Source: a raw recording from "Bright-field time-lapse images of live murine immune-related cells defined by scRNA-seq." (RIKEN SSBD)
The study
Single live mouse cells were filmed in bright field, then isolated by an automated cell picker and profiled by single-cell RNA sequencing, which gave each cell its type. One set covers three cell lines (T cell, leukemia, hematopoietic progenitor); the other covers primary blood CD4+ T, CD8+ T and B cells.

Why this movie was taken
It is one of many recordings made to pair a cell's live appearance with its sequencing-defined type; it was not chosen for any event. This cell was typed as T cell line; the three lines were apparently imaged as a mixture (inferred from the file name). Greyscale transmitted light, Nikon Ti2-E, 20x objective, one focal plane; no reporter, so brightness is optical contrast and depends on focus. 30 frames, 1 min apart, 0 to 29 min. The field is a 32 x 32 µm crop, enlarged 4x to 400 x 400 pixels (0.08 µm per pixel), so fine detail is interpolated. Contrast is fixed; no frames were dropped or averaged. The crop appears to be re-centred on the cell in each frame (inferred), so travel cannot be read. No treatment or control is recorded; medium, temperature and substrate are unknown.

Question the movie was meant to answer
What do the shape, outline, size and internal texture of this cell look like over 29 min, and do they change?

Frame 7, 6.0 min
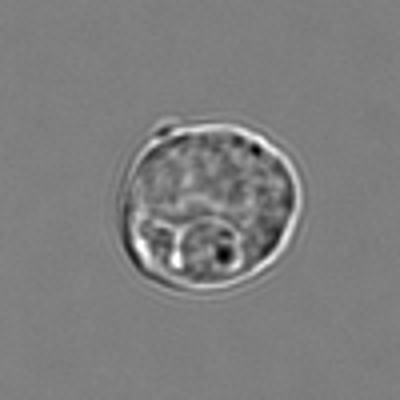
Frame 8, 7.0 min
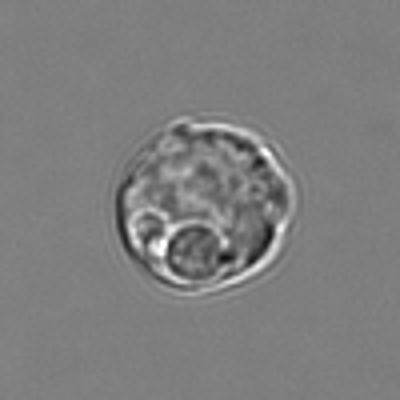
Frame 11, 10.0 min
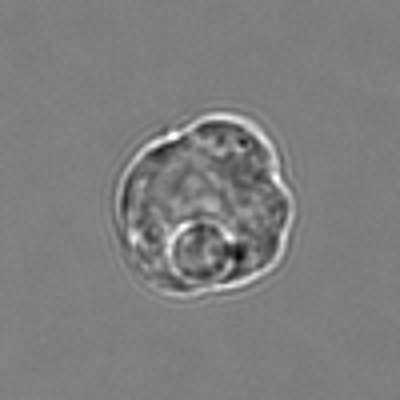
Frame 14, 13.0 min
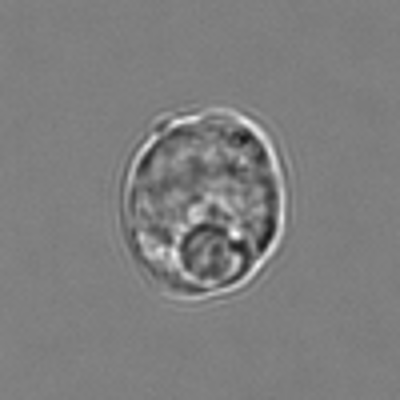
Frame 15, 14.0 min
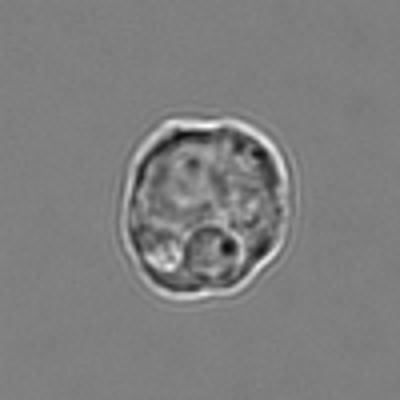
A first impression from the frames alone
A long-lived, oversized compartment with mottled content that could be engulfed material. Seen: a sharply rimmed round body keeps about the same size for 23 min and always shows texture inside instead of a clear lumen. The background does not explain it. Inference: a swollen endolysosome is possible, but so is an engulfed apoptotic body or cell fragment, or material lying on the cell. Because three lines were apparently imaged together, engulfed material from another line could add foreign transcripts to this cell's profile. That makes this a possible concern for pairing image with type, not only a morphological oddity. A single focal plane cannot separate inside from on top.

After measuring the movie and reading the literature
Lasting round compartment in one T-line cell
One mouse T-line cell of the six cells examined shows a round body about 4.5 to 5 micrometres wide that keeps its size for 23 minutes, but the mottling over it is no stronger than in the rest of the cell, and this movie cannot say whether it is a vacuole, swallowed material or something lying on the cell.

The tests that would identify this body (a z-stack, lysosome, DNA and line-specific labels, the cell's own transcripts) cannot be run here. My attempt to test for solid content from the movie alone failed a real-image control. Identity is therefore open.

What is seen: in one T-line cell of six cells examined (one of four T-line cells), a round body sits at or near the granular pole. A size-limited ring search beats every one of 150 frames from the other five cells in 22 of 30 frames. The cut-off was set after seeing the scores; at a looser one the contrast is 23 of 30 against 20 of 150. From frame 7 to the end its edge diameter stays near 4.5 µm, 5 µm to the bright rim, while the cell changes shape. When it arose is not known: it sharpens over frames 6-8, which could be focus.

The first reader's key step was from mottling to content. Texture is present in all 24 frames, but so it is everywhere in the cell. Over all frames it is slightly stronger than control discs (1.10 times, p=0.049). In the 11 frames with no dark droplet over the body the ratio is 0.95, and the body ranks at about the middle of discs elsewhere. Cytoplasm above and below a vacuole would give this look (inference), so mottling does not indicate solid material.

Some measurements go against a vacuole. The interior is darker than the median control disc in 23 of 24 frames, although below the 5th percentile in only 6. Its rim usually has the same polarity as the cell edge, and the inverse trend that would favour a vacuole is not significant. The lack of a lasting internal pattern no longer counts: the same test cannot recognise the rest of the cell when rotation is allowed.

Single-plane imaging could make an object above or below the cell look internal; the body does not overhang in 24 of 24 frames, or overhangs in 1 with a tighter mask. Cropping and fourfold enlargement smooth fine texture, but did not create a ring in the other movies. No frames were averaged (record).

I favour a swollen endolysosome or macropinosome-like vacuole (0.55) over engulfed material (0.22). Material from another line, with foreign RNA, is about 0.05 and has no direct evidence. The nearest paper opened describes drug-induced large endolysosomal vacuoles, with under 3% of control cells vacuolated. What is left as new is one untreated T-line example.

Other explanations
1. Engulfed apoptotic body or cell fragment from any line, about 0.22. For: size, sharp rim, interior darker than the median control disc in 23 of 24 frames, polarity like the cell edge in most frames. Against: no uptake is filmed in 30 frames; no shrinkage in 23 min, though digestion can be slower; texture not above the rest of the cell in 11 droplet-free frames. Persistence neither supports nor opposes it.
2. Material lying on or under the cell, about 0.1. For: one focal plane. Against: no overhang in 24 of 24 frames, but this is sensitive to the outline (1 of 24 with a tighter mask) and a particle over the cell's middle would not overhang.
3. Dense intrinsic body (lipid or protein inclusion, nuclear lobe), about 0.1. For: constant size, dark interior. Against: small dark droplets look different from it; no DNA label.
4. Focus, crop or interpolation artefact, about 0.03. Against: 22 of 30 frames here, 0 of 150 controls under the same processing.
5. Foreign transcripts from another line: a subset of rival 1, about 0.05 overall. No direct evidence, and the expression data were not available.

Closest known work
NEAREST: PMC10803372 (opened passages): inhibiting PIKfyve/p38 gives large Rab7-positive late-endosome/lysosome vacuoles; over 2 µm they are mostly empty by electron microscopy; under 3% of control (DMSO) cells vacuolated. Same: large, light-visible round vacuoles. Differs: drug-induced, non-lymphoid cancer lines, molecular markers. Left as new: one untreated mouse T-line cell with one such body followed for 23 min, of unproven identity.
PMC6695441 (opened passages): all 21 normal tissue lines engulfed dead cells at varying rates, shown with two dyes and z-stacks. Same: round body inside a non-professional phagocyte. Differs: tissue lines, labels that prove uptake.
PMC6123646 (opened passages): B cells take up 1 and 3 µm antigen-receptor-targeted beads through RhoG; it cites earlier TCR-driven phagocytic antigen uptake by T cells. Differs: B cells, beads, smaller targets.
PMC11081631 (opened passages): 20x imaging with 21-plane stacks, picking, scRNA-seq of human RPE cells. Same workflow type, different question.
PMC8262260, PMC12869388 (not opened, search entries): doublet detection; engulfment model. Not this case.

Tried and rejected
Persistence of the internal pattern, withdrawn as evidence. With rotation, consecutive and distant frames matched alike (0.67 vs 0.68, p=0.89), without rotation 0.43 vs 0.34 (p=0.46), and synthetic rotated copies scored 0.92-0.99. But a real control, the rest of the same cell, is not distinguished with rotation either (0.76 vs 0.73, p=0.40). Without rotation the rest of the cell does persist (0.65 vs 0.56, p=0.004, n=107 and 170), a gap of the same size as the body's with n=23. So the test lacks power for a rotating or refocused body.
Ring search including small radii: locked on to small droplets; replaced in a check. Rim against cell-edge polarity: not significant. Timing the onset: focus and formation inseparable. Automatic droplet tracking: jumped between dots.

